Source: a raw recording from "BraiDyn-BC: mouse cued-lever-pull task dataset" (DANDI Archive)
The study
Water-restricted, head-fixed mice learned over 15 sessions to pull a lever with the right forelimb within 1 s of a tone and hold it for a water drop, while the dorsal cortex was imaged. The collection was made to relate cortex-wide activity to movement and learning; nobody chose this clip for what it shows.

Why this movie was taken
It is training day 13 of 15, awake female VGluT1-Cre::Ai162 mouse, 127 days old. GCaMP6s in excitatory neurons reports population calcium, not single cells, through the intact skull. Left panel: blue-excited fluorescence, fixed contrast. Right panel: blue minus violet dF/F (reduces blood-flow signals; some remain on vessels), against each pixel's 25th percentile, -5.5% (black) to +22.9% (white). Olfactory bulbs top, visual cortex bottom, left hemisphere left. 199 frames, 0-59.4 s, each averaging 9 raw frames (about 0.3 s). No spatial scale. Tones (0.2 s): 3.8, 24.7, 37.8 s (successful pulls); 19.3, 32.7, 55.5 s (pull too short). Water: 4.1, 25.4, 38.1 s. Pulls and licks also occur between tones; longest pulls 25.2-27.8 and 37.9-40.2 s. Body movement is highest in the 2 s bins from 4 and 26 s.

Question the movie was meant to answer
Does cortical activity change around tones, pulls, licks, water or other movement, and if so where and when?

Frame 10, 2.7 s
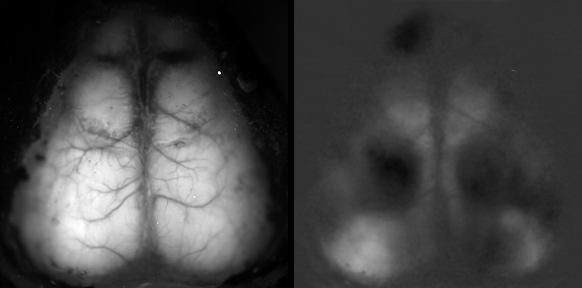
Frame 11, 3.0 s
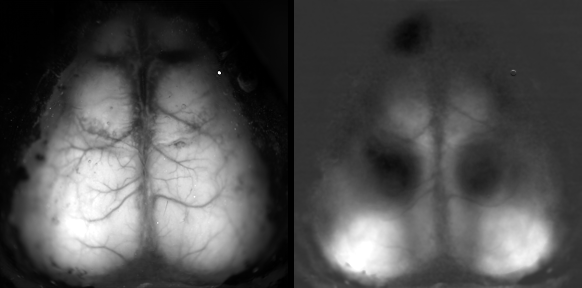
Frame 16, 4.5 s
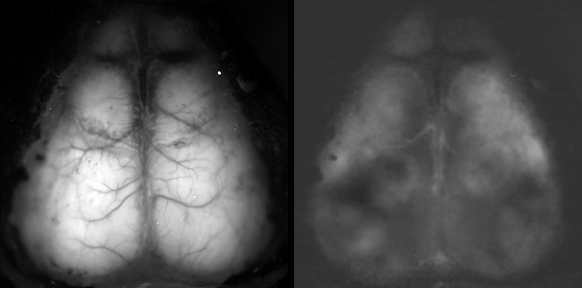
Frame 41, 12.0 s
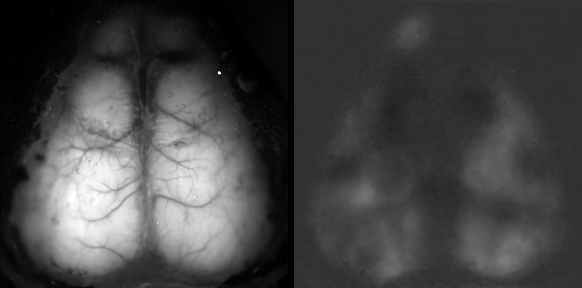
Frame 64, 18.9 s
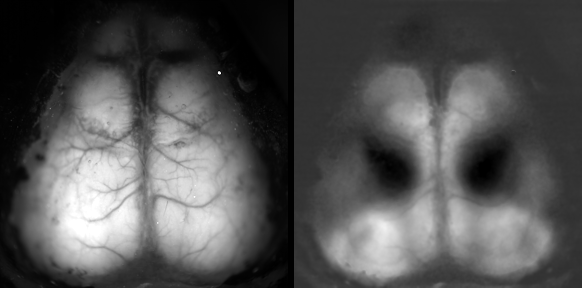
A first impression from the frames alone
A one-sided left medial visual focus comes 1.5 s before two of the bilateral visual bursts. Seen: at 1.5 s and 52.5 s left visual cortex holds a compact medial focus while right visual cortex is at or below reference, deeply so at 52.5 s. In both cases the two sides are strongly and nearly symmetrically active 1.5 s later (3.0 and 54.0 s). The notes describe each focus, but not that place, asymmetry and lead time recur. Inference: the burst may have a local precursor, such as a gaze shift, a retinotopic spot or a seed site, before a shared drive recruits both sides. Against a general rule, right visual cortex led before 31.8 s.

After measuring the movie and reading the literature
One-sided visual spots do not reliably forecast bursts
A small patch at the inner edge of a mouse's left visual cortex lit up alone about 1.5 seconds before two large two-sided flashes, but the other six large flashes in the clip had no such strong left patch before them, and uneven left-right activity in what is probably this part of visual cortex is already known.

The tests that would settle the idea could not be run: there is no eye trace, retinotopic map, raw frame rate or whole session here. The test that could be run, asking whether other bursts share the precursor, came out against it.

The visual cortex of this awake mouse produces repeated large, nearly symmetrical bursts. Two of them, at 3.0 and 54.0 s, came 1.5 s after a compact spot at the inner edge of left visual cortex while the right side was at or below its reference. This is seen: spots of 15.9% and 11.5%, about 11 px apart, with the right patch at -0.3% and -4.7%. Blue fluorescence alone shows it, so the blood-flow subtraction did not make it.

A strong left focus preceded 2 of 8 large bursts, exactly the two selected, and 0 of the other 6. Across the five other movies it preceded 1 of 42, with another burst in between. With the two chosen bursts included, pre-burst imbalance in this clip is above shifted controls (p<0.01), and a left-sided excess gives p 0.03-0.06. Without them it vanishes (p 0.58 and 0.84), although the same test finds an injected focus in 98% of runs. Two leads in this range would arise by chance with probability 0.015-0.044 before allowing for the after-the-fact choice of side, place and lag.

The detailed sequence also argues against a seed. The first left spot begins together with an equal right spot that then goes out. Both foci fade before the burst rises, and it rises from other parts of visual and midline cortex. Averaging 0.3 s per frame could hide fast spread. Mirror-image right foci occur too, at 21.3 and 45.6 s.

What recurs is left-right disagreement in medial visual cortex. In 3 of 3 movies of this mouse, and 44 of 45 region placements, it is less correlated across the midline than lateral visual cortex; in two other mice the difference is small or absent. Shimaoka and colleagues (PMC6510533) reported less bilateral activity in monocular V1. That the patch is monocular V1, and that a gaze shift or sight drives it, are inferences. The chance pairing of such foci with frequent bursts is the best explanation, not a proven one.

The source paper describes task-aligned activity and sensory validation and does not mention these foci in the text read; its figures could not be viewed. The observation is real, the precursor unsupported, and what remains is known.

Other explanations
1) A gaze shift or something seen in the right far visual field excites left medial V1, then arousal or movement drives the burst. About 13%. For: fixed compact patch, opposite sign on the right; saccade-responsive cells exist across mouse visual cortex (PMC10506534). Untested: the decisive test, eye trace against focus and burst, cannot be run here. This overlaps the best explanation for the drive of a focus and differs only in linking it to the burst.
2) Local precursor or seed that recruits both sides. About 4%. For: equal lead twice. Against: 0 of 6 other large bursts have a strong left focus; at 31.8 and 37.2 s both visual cortices were mostly at or below reference about 0.6 s earlier; the focus fades and the burst rises elsewhere.
3) Processing artefact (blood-flow subtraction, baseline, averaging). About 3%. The subtraction did not make the focus (blue alone). A fixed per-pixel 25th-percentile baseline sets where zero lies, so 'below reference' is relative, but cannot make a spot rise and fall. Averaging 9 raw frames could hide fast spread between focus and burst and limits lead equality to about 0.3 s. A 59.4 s excerpt makes a two-event coincidence easy to find.
4) Task event. About 2%. No tone, pull, lick or water recorded at 0-3 or 51-54 s (metadata); load-sensor movement was low, though small face or eye movements are not covered.

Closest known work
PMC6510533 (opened), Shimaoka et al. 2019, nearest: ongoing widefield activity is largely bilateral, with lower than expected bilateral correlation in monocular V1. Same: large bilateral fluctuations with a less bilateral V1 part in awake task mice. Differs: retinotopy mapped there, not here; no event-level test of one-sided foci before bursts in the passages read. Left as new: only the lead-time claim, which failed here.
PMC5218535 (opened): V1 map reaching about 90 degrees azimuth; general layout only.
PMC10506534 (opened): saccade-responsive neurons in mouse visual areas; no widefield precursor in the passages read.
PMC9534749 (abstract only): saccade responses in V1 with a pulvinar input.
PMC5550430 (abstract only): induced V1 seizures start as standing waves; pathological and far larger.
PMC7835516 (abstract only): local focus before whole-cortex bursts under isoflurane in rats, spread typically <100 ms.

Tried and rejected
Burst thresholds 6, 8, 10, 12%, circular-shift null, leave-two-out; interval-shuffled null; same counts in six movies with injected-focus positive control and ROI or midline jitter. An earlier version of this report said the medial-lateral difference ran the same way in all six movies; jitter showed it is firm only in this mouse, so it was narrowed. It also said no other movie repeats the lead; one day 3 burst does by count. ROI-free mirror differences: the largest left excesses are frames 7 and 176, near x92-93, but excesses of both signs recur at other places and times. Blue-only check. Olfactory bulb falls during the first sequence, not pursued. Not possible: eye trace, retinotopic registration, raw frame rate, whole session.

